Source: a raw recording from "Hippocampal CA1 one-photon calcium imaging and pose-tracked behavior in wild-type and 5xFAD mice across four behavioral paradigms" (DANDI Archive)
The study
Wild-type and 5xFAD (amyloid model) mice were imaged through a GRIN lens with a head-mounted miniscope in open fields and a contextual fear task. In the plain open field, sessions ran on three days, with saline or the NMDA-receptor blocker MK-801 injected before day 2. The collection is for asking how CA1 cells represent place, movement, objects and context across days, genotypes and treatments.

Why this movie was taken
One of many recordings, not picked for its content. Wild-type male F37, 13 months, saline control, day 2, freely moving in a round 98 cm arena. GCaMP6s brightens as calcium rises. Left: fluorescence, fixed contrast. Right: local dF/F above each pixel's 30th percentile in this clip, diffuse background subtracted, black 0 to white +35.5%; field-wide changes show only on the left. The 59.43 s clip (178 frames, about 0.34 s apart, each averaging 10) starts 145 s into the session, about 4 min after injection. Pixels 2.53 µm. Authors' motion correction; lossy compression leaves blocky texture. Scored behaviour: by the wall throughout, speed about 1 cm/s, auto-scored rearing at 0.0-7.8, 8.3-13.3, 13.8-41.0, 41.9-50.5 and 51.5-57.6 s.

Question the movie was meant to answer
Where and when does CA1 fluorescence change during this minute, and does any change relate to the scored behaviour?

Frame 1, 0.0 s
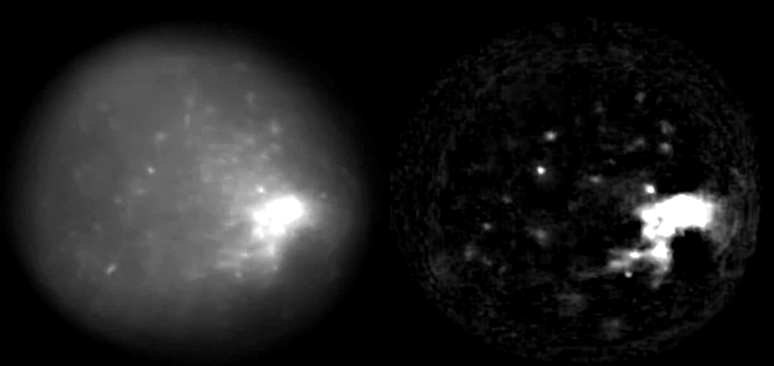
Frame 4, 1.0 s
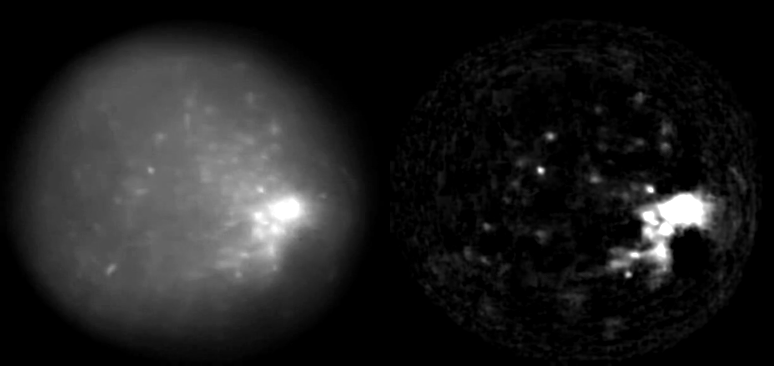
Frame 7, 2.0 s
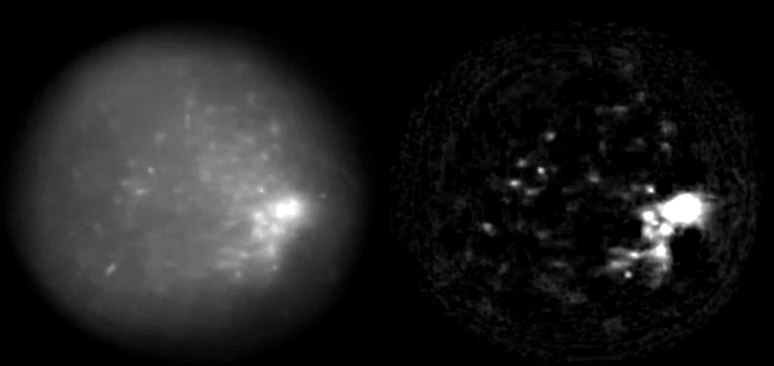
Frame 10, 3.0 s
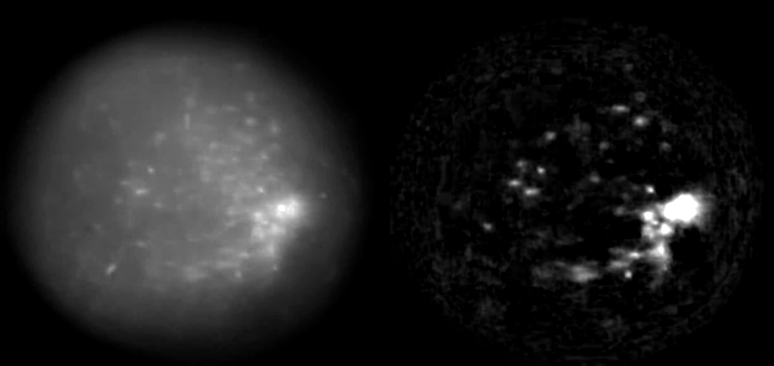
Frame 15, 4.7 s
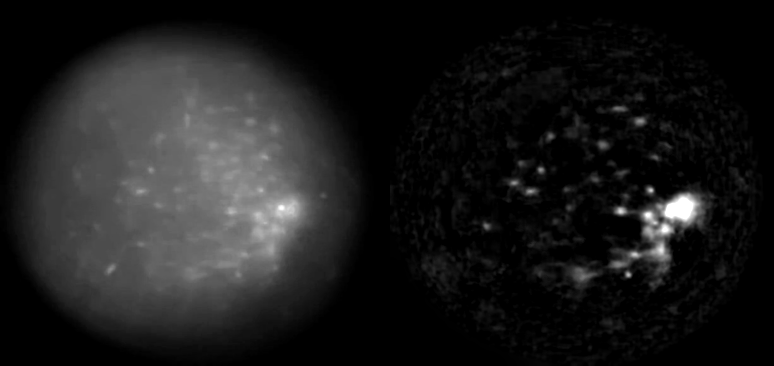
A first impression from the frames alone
Large multicellular calcium load already decaying at clip start, at a site that produced a sliding patch the day before. Frames show a patch of about 170 by 110 µm, above the top of both scales, that only recovers: it resolves into soma-sized bodies, a two-lobed core by 7-10 s, and a faint remnant by 25.9 s. Per the notes, its half-decay (about 4 s) resembles that of isolated cells, so continued firing is not needed. Also per the notes, a patch slid at about 15 µm/s from the same site one day earlier. Inference: a recurrent hot spot, either the tail of a local calcium microwave or a focal discharge, in a wild-type saline control that would be used as a baseline. Onset and any front lie before this clip.

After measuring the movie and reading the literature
Calcium flares share a site on two days
In both one-minute clips opened from one control mouse, a large many-celled calcium flare filled the same part of the hippocampus; on day 1 it is seen to travel slowly, on day 2 only its fading is filmed, and the likeliest but untested cause is a known side effect of the virus that delivers the calcium indicator.

What could not be tested comes first. The day-2 onset precedes the clip, so travel on day 2 is unseen, and nothing here measures expression, cell type or electrical activity. The viral cause is inference.

What is seen on day 2 is one multicellular calcium load, already fading. Its connected region covers 21,900 µm² in frame 1 and 2,150 µm² by frame 31, breaking into soma-sized bodies. Of 38 local spots, 29 are unclipped and all 29 fall from the start; 9 are clipped and could have risen briefly. Distant tissue is nearly flat. Decay (3.9-5.7 s) is no slower than isolated spots (crude median 6.0 s), so continued firing is not required.

What is seen on day 1, in the same field, is a whole event: a weak focus grows to 183 µm while its peak creeps about 11 s across the sheet. With local background removed, 32 of 38 spots rise in spatial order at 16.4 µm/s, better than all 2,000 shuffles. Wide-field fits gave 29-32 µm/s, inflated by scatter. The footprints overlap by 78%; rotated placements match as well only within 20 degrees (3 of 36).

So 2 of 2 clips of this mouse, and 0 of 4 clips of other mice, hold such an event; smoothed peak dF/F is 2.02 and 3.10 against at most 0.58. The claim covers one mouse and two minutes.

The nearest opened paper, PMC11265795, describes microwaves of 200-300 µm and 5-25 µm/s after AAV indicator at 1x10^13. This mouse had about that titre, 300 nl. I put a microwave at about 72%. Against it: width just under that range, a CAG promoter, slower decay on day 2 than day 1 at the same pixels, and no brighter baseline in the patch. Focal discharge and an astrocyte wave remain open. Drug-evoked spreading waves are faster, field-wide and longer. Neither saline nor rearing explains both days.

Processing cannot have made it: the raw-scale panel shows it, and 0.34-s averaging is short against these times, though it could hide fast flashes. Scatter widens the patch; the excerpt hides its onset.

Left as new is modest: a one-photon, freely moving, CAG-driven case, and two events sharing territory on successive days. A hint of reversed direction failed its test (rho -0.19, p 0.46, 18 spots), and apparent silencing failed a matched-sector control. Next: the raw frames before 145 s and a scan of every F37 session.

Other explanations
1. Focal epileptiform discharge (about 12%). For: large co-activation. Against: slow front, no repeated flashes in either clip. No electrical record, so untested; may overlap with microwaves, whose electrical correlate is unknown.
2. Astrocyte calcium wave (about 10%). For: CAG is not neuron-specific, and about 15 µm/s is in the astrocyte range (established knowledge). Against: closely packed soma-sized spots, decay no slower than isolated spots. Cell type untested.
3. Spreading depolarization (about 3%). Against: confined; proconvulsant-evoked CA1 waves cross the field at about 1 cm/min and dissipate over 1-3 min.
4. Optical, motion, processing or excerpt artefact (about 2%). The right panel's percentile baseline and background subtraction cannot make it, as the raw-scale left panel shows it. Averaging 10 frames blurs 0.34 s, far shorter than the 11-s day-1 travel or 4-s decay; it could hide fast flashes. One-photon projection and scatter widen the patch and halo. The excerpt removes onset, and clipping hides the core's first 2-4 s. A pre-clip artefact is unlikely given cell-by-cell decay.
5. Normal co-firing or rearing-driven activity (about 1%). Against: one decay during near-continuous scored rearing; the day-1 event came with none scored.

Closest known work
PMC11265795 (opened in passages plus the Discussion): aberrant CA1 calcium microwaves after AAV indicator expression. Same: wild-type mice, GCaMP6s, about 1x10^13 titre, confined slow wave, overlapping speed. Differs: two-photon, synapsin promoter; here one-photon GRIN, freely moving, CAG promoter, 13 months. It says other constructs or promoters cannot be excluded. Left as new: this setting, and 2 of 2 events in one mouse sharing a site on successive days, which the passages read do not address.
PMC4770289 (opened in part): drug-evoked spreading wave in CA1 seen by microendoscope; field-wide, about 10 times faster, 1-3 min recovery.
PMC5604087 (not opened, abstract): frequent epileptiform events in GCaMP6 transgenic cortex.
PMC10998915 (not opened, abstract): viral GCaMP6s in dentate gyrus causing tonic-clonic seizures.

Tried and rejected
- Opposite travel direction on day 2: frame-1 amplitude relative to day-1 peak at hand-picked sites hinted at it, but across 18 spots unclipped on both days the ratio is unrelated to day-1 recruitment order (rho -0.19, p 0.46; 23 spots, rho -0.08, p 0.71). Dropped.
- Direction from the decay-time map: dropped, as the fast halo recurs at the same pixel on day 1.
- Chronically silent or post-event silenced patch: a first count suggested quiet; with matched sectors it was as active as its neighbours before the day-1 event (0.98% v 0.69-0.93%), and afterwards both it (0.22%) and adjoining sectors (0.18-0.48%) were lower. Not supported.
- Second wave at 53-59 s near (273,171): 21-24 raw units against at least 85 for the patch; a small cluster, not called a wave.
- High-expression hot spot: baseline not above its ring; inconclusive near the edge.

